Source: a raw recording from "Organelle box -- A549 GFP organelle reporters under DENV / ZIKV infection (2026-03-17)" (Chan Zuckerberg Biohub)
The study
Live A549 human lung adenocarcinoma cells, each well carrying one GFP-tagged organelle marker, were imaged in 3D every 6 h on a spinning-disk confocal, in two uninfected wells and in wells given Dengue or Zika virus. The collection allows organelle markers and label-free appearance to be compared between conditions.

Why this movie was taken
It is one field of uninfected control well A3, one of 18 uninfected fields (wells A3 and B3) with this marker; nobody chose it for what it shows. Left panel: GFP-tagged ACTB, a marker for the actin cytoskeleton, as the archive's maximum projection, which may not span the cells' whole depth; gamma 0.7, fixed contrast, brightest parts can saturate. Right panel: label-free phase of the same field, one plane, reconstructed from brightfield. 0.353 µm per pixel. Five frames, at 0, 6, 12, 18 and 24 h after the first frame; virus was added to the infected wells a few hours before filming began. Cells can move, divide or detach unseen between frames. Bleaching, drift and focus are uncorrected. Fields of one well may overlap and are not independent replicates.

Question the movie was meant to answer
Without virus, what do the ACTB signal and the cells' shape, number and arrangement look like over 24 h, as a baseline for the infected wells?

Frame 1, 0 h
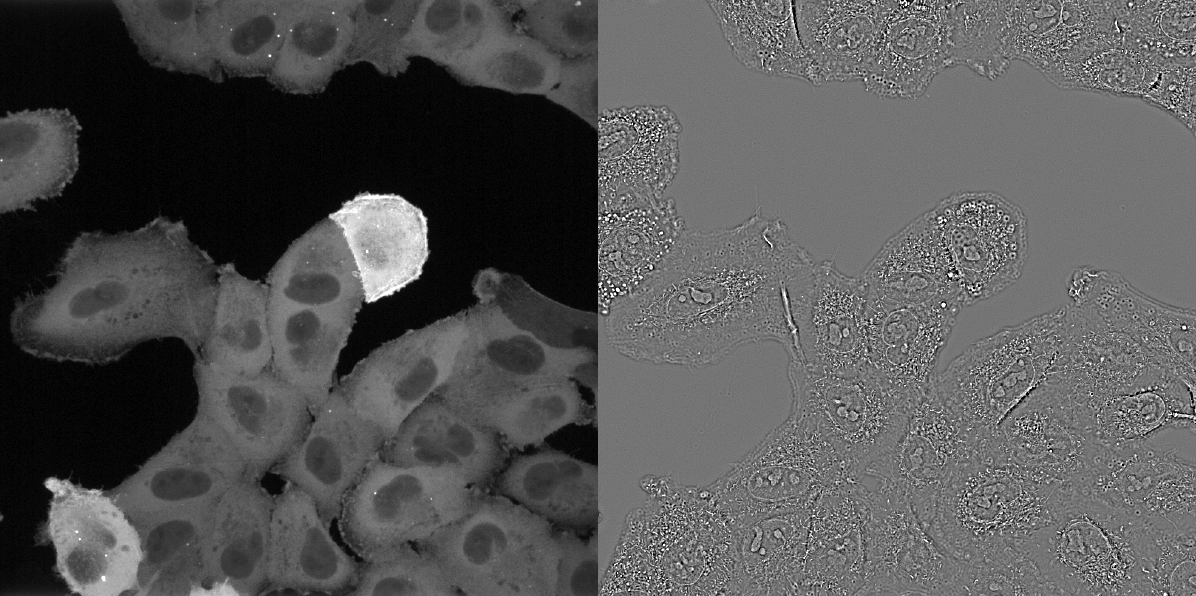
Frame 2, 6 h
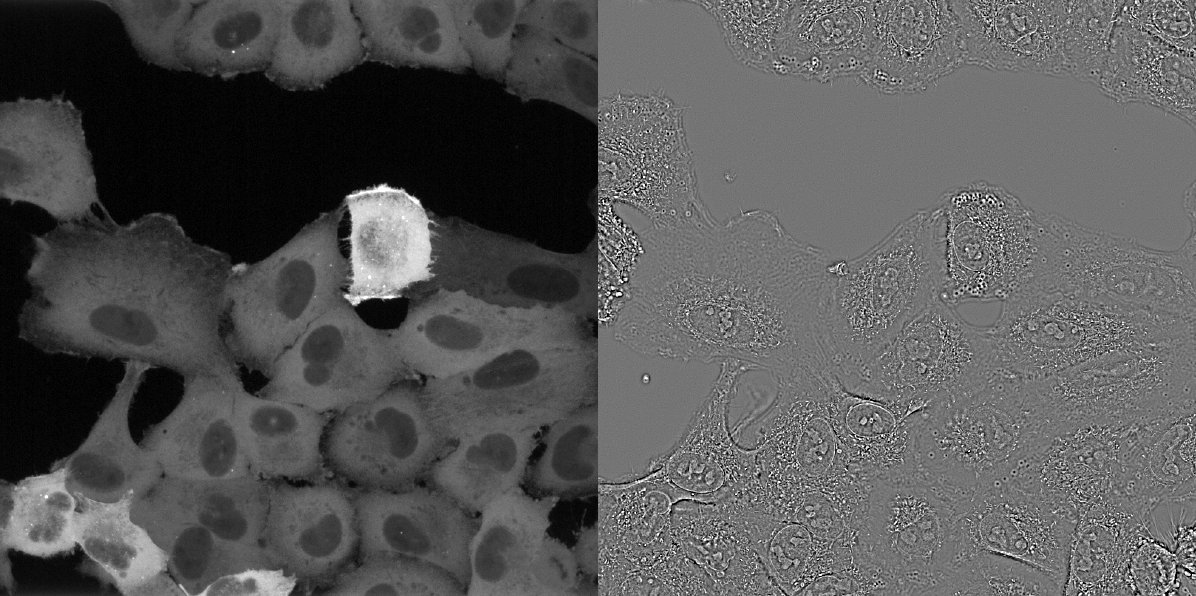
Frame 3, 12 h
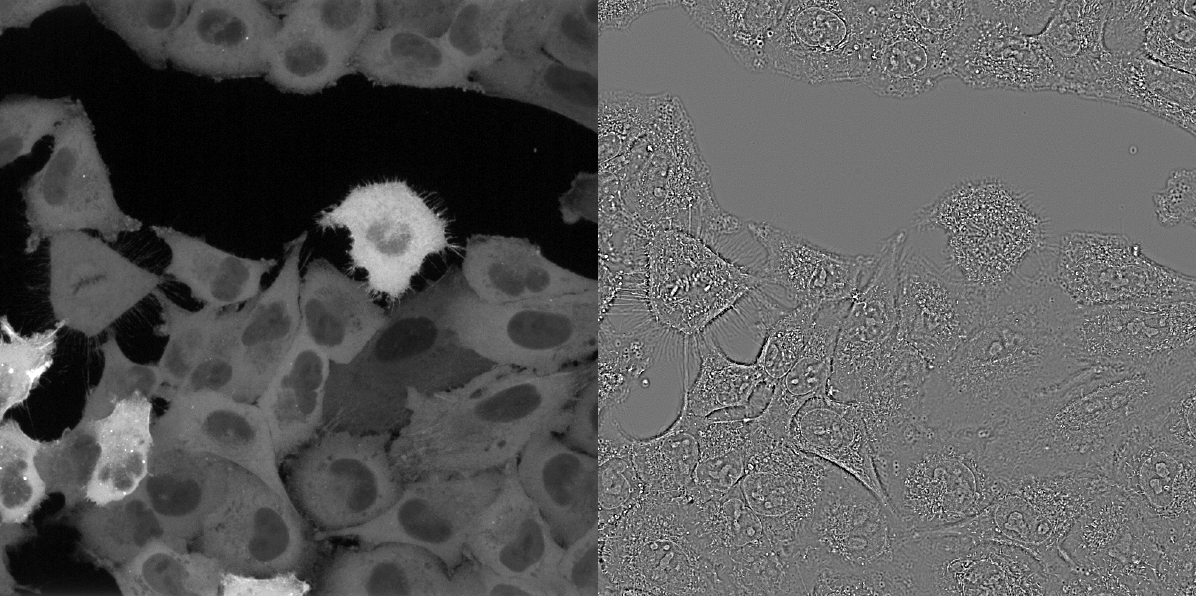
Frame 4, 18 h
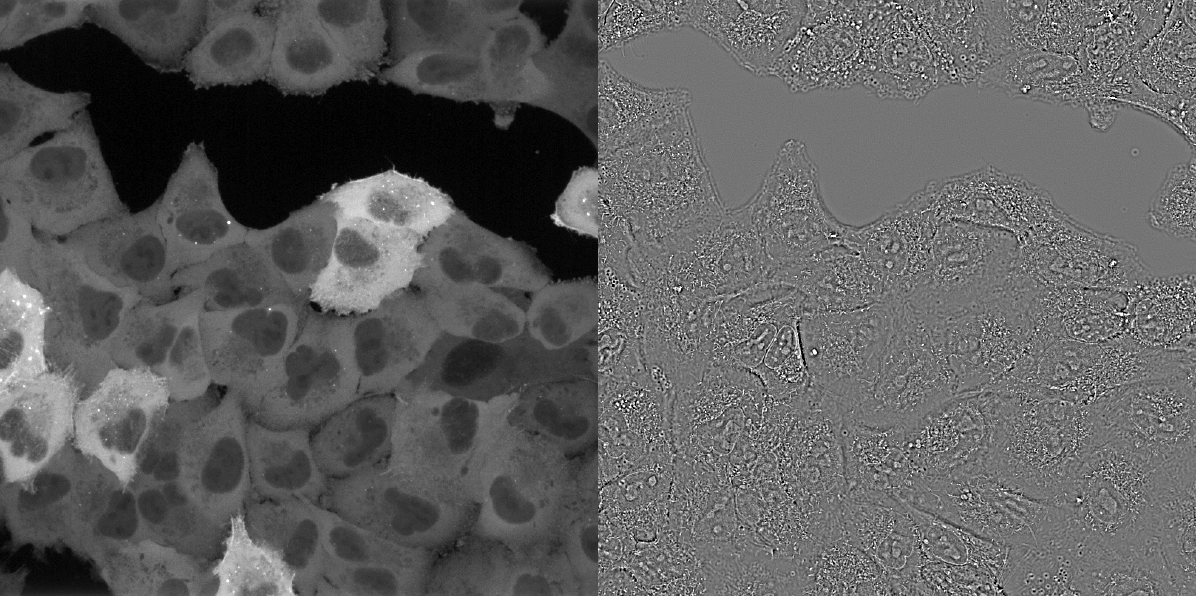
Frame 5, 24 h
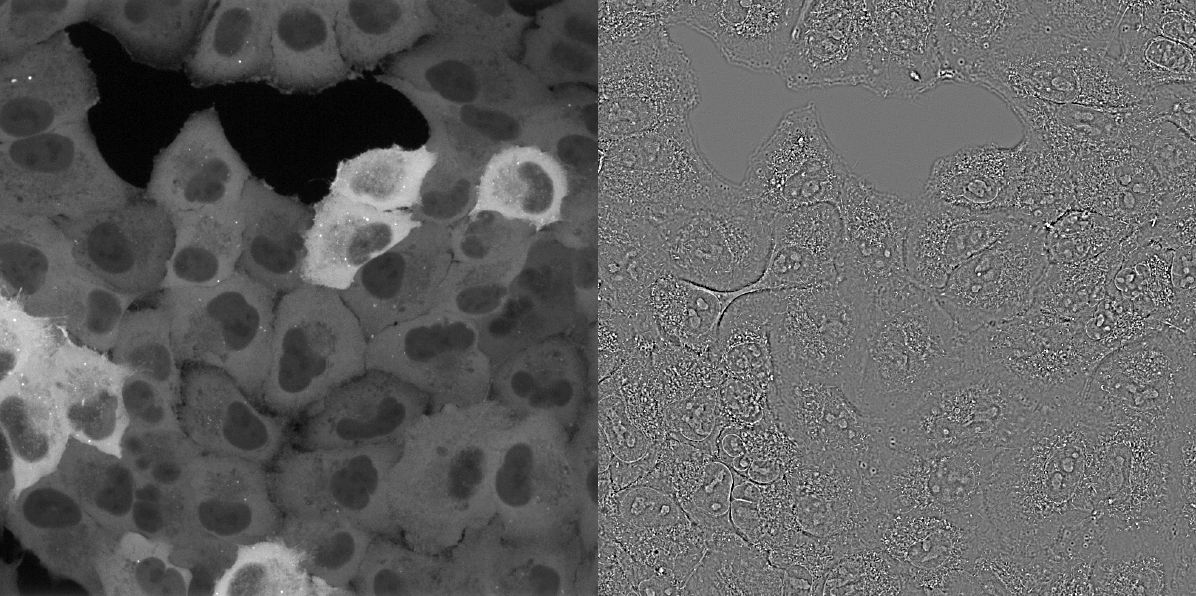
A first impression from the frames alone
Cluster of small separate ACTB-poor bodies, resembling fragmented or multiple nuclei, persists for at least one interval in an uninfected sheet. Seen: several small, smooth, ACTB-excluding bodies sit close together at 18 h and again at 24 h. They are much smaller than neighbouring nuclear shadows, and no clear cell border separates all of them. At 6 and 12 h, lobed nuclear shadows already lie in this general area. Known: failed or abnormal mitosis can leave multiple nuclei or micronuclei, and aneuploid carcinoma lines are prone to this. Inference: this may be a multinucleated or micronucleated cell, or progeny of a faulty division, that stays attached and spread rather than dying. Vacuoles, or overlapping nuclei of separate cells, remain possible. It matters as a baseline because similar shapes in infected wells could be misread as a viral effect.

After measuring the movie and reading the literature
Two neighbouring uninfected cells carry split nuclei
In one uninfected lung-cancer cell sheet, a cluster of small dark bodies is best read as five small nuclei shared between two adjoining cells; other uninfected fields also contain split nuclei, and how these ones arose was not seen.

What cannot be tested comes first: no DNA, lamin or membrane channel is shown, and frames are 6 h apart, so neither the content of the bodies nor their origin is directly seen. The one test of the sister idea that could be run went partly against it (below).

The bodies are real and almost certainly nuclei. All five are about as dark relative to local cytoplasm (0.66-0.73) as whole nuclei beside them (0.64-0.69). In 24 h phase, five of five have a smooth rim and four of five clear nucleolus-like grains. Projection could hide links between lobes or overlay stacked cells, but phase is a single plane from a separate channel and shows the same outlines. At 18 h only four bodies are resolved and phase is poorly focused, so the cluster persists but individual bodies are not followed.

The first reader saw no clear border. At 24 h a dark phase line separates three bodies (48, 21, 10 µm²) from two abutting ones (128 µm² together); neighbouring nuclei measure 149-217 µm². Two cells is therefore likelier than one multinucleated cell, although cytoplasmic GFP is similar on both sides and the line is not resolved at 18 h.

Origin is inference. At 12 h the place holds one round nucleus of 218 µm², and at 18 h two facing groups. The lobed shadow at 12 h seems to be a separate continuing neighbour. One faulty division is plausible (about even odds). Total area hardly changes (218, about 230, 207 µm²), which fits fragmentation too. In field 1_5 a round nucleus at 18 h gives way to facing groups of three and two at 24 h; again no division was seen.

In four uninfected fields at 24 h I estimate about 20 multi-body cells, only four of them in clear facing pairs, both pairs in well A3 and none in two fields of well B3. That is a rough, unblinded count without a chance expectation. It shows split nuclei are ordinary here, and it does not show that sisters usually share them. Probably just-divided doublets in 2_5 also appear to have irregular nuclei, so some of this may be a passing post-division shape.

The record has no paper and no mention of nuclear shape. Nearest opened work: micronuclei persist in surviving HeLa cells, including untreated micronucleated controls. What remains is an A549 example seen without a DNA stain, a new case of a known kind. The practical point: small or multiple nuclei appear in 4 of 4 uninfected fields, so they should not be called viral without a matched count; I did not measure whether infection changes their number.

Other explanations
1. Two multinucleate neighbours that are not sisters: about 0.25. For: split nuclei are common (about 20 cells in four fields), 6 h gaps, cell movement. Against: facing arrangement, no such pair nearby at 12 h.
2. One multinucleated cell (mitotic slippage or cytokinesis failure): about 0.17. For: conserved total area; similar cytoplasmic GFP above (68-75) and below (72-75); border not resolved at 18 h. Against: dark phase line at 24 h.
3. Lobed nuclei with links out of plane, so that some "separate" bodies are joined: about 0.3 for at least one gap, compatible with the above. For: lobed nuclei are very common here. It may also be a short post-division shape: in 2_5 at 24 h, two phase-bright doublets, probably just divided, appear to have irregular or lobed nuclei. If so it is ordinary, not faulty.
4. Vacuoles or apoptotic bodies: about 0.03. Against: grains, nuclear grey level, attached spread cells.
5. Five separate ordinary cells: about 0.03. Against: no border around each body; the upper three share one granular cytoplasm.
6. Viral effect: excluded by the uninfected label.
Raw-data handling: a maximum projection could overlay nuclei of stacked cells or hide thin links, and could make neighbours look like one cell. It is unlikely to create the five bodies, since the independent single-plane phase shows rims at the same places. Gamma and fixed contrast change the ratios but not the outlines. No averaging was involved.

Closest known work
Nearest opened: PMC7502055 (passages). HeLa H2B-GFP with etoposide plus untreated micronucleated controls, filmed every 10 min for 96 h; most micronuclei persist and cells divide again. Same: small nuclei persisting in surviving cells, untreated controls included. Differs: HeLa, DNA label, 10-min frames. What is left as new: only the line and the label-free/ACTB-exclusion view; my data are weaker (no DNA label).
PMC6199859 (passages): A549; a significant polynucleated giant-cell fraction with staurosporine "but not in untreated cultures". Same line; its untreated baseline does not describe small split nuclei.
PMC2464777 (passages): HK2 lung carcinoma; multinucleate cells rare in controls, raised by chrysotile.
PMC5180086 (passages): Zika raises abnormal mitosis and micronuclei over mock in human neural progenitors; different cell type.
PMC11880189 opened, no match for A549/baseline/untreated.
Abstract only, not opened: PMC13325660 (viable spontaneous multipolar mitosis), PMC12695650 (spontaneous micronucleated cells), PMC6505630, PMC6051344.

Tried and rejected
Automatic count of small dark bodies (8-75 µm²) at 0 and 24 h in six movies: 141 candidates, all now viewed. 16 of 141 judged clear separate bodies: main 4, 1_5 5, 2_4 3, 2_5 2, DENV 2, ZIKV 0; most of the rest are lobes, nucleoli, parts of whole nuclei or gaps between cells. The method is too poor for a rate: it merged or missed bodies visible by eye (in the target cluster it kept 2 of 5). The first 120 were shuffled and unlabelled, but I had already seen some of the cells; the last 21 were scored with labels available. ZIKV 0 is uninformative, since multi-body cells are visible by eye in its first frame. No virus comparison is drawn.
Facing-pair test: 4 of about 20 multi-body cells in clear pairs; against "sisters usually share it". No chance expectation was computed, so pairing above chance is not shown.
Metaphase-like cell at 12 h, upper left, rejected as parent: about 60 µm away with cells between.
A pair of rounded cells at 18 h in 1_5 lies near a second multi-body cluster at 24 h, but identity is uncertain and it is not counted.
GFP brightness cannot identify sisters: neighbours (78-81) are nearly as bright as the two cells (68-75).

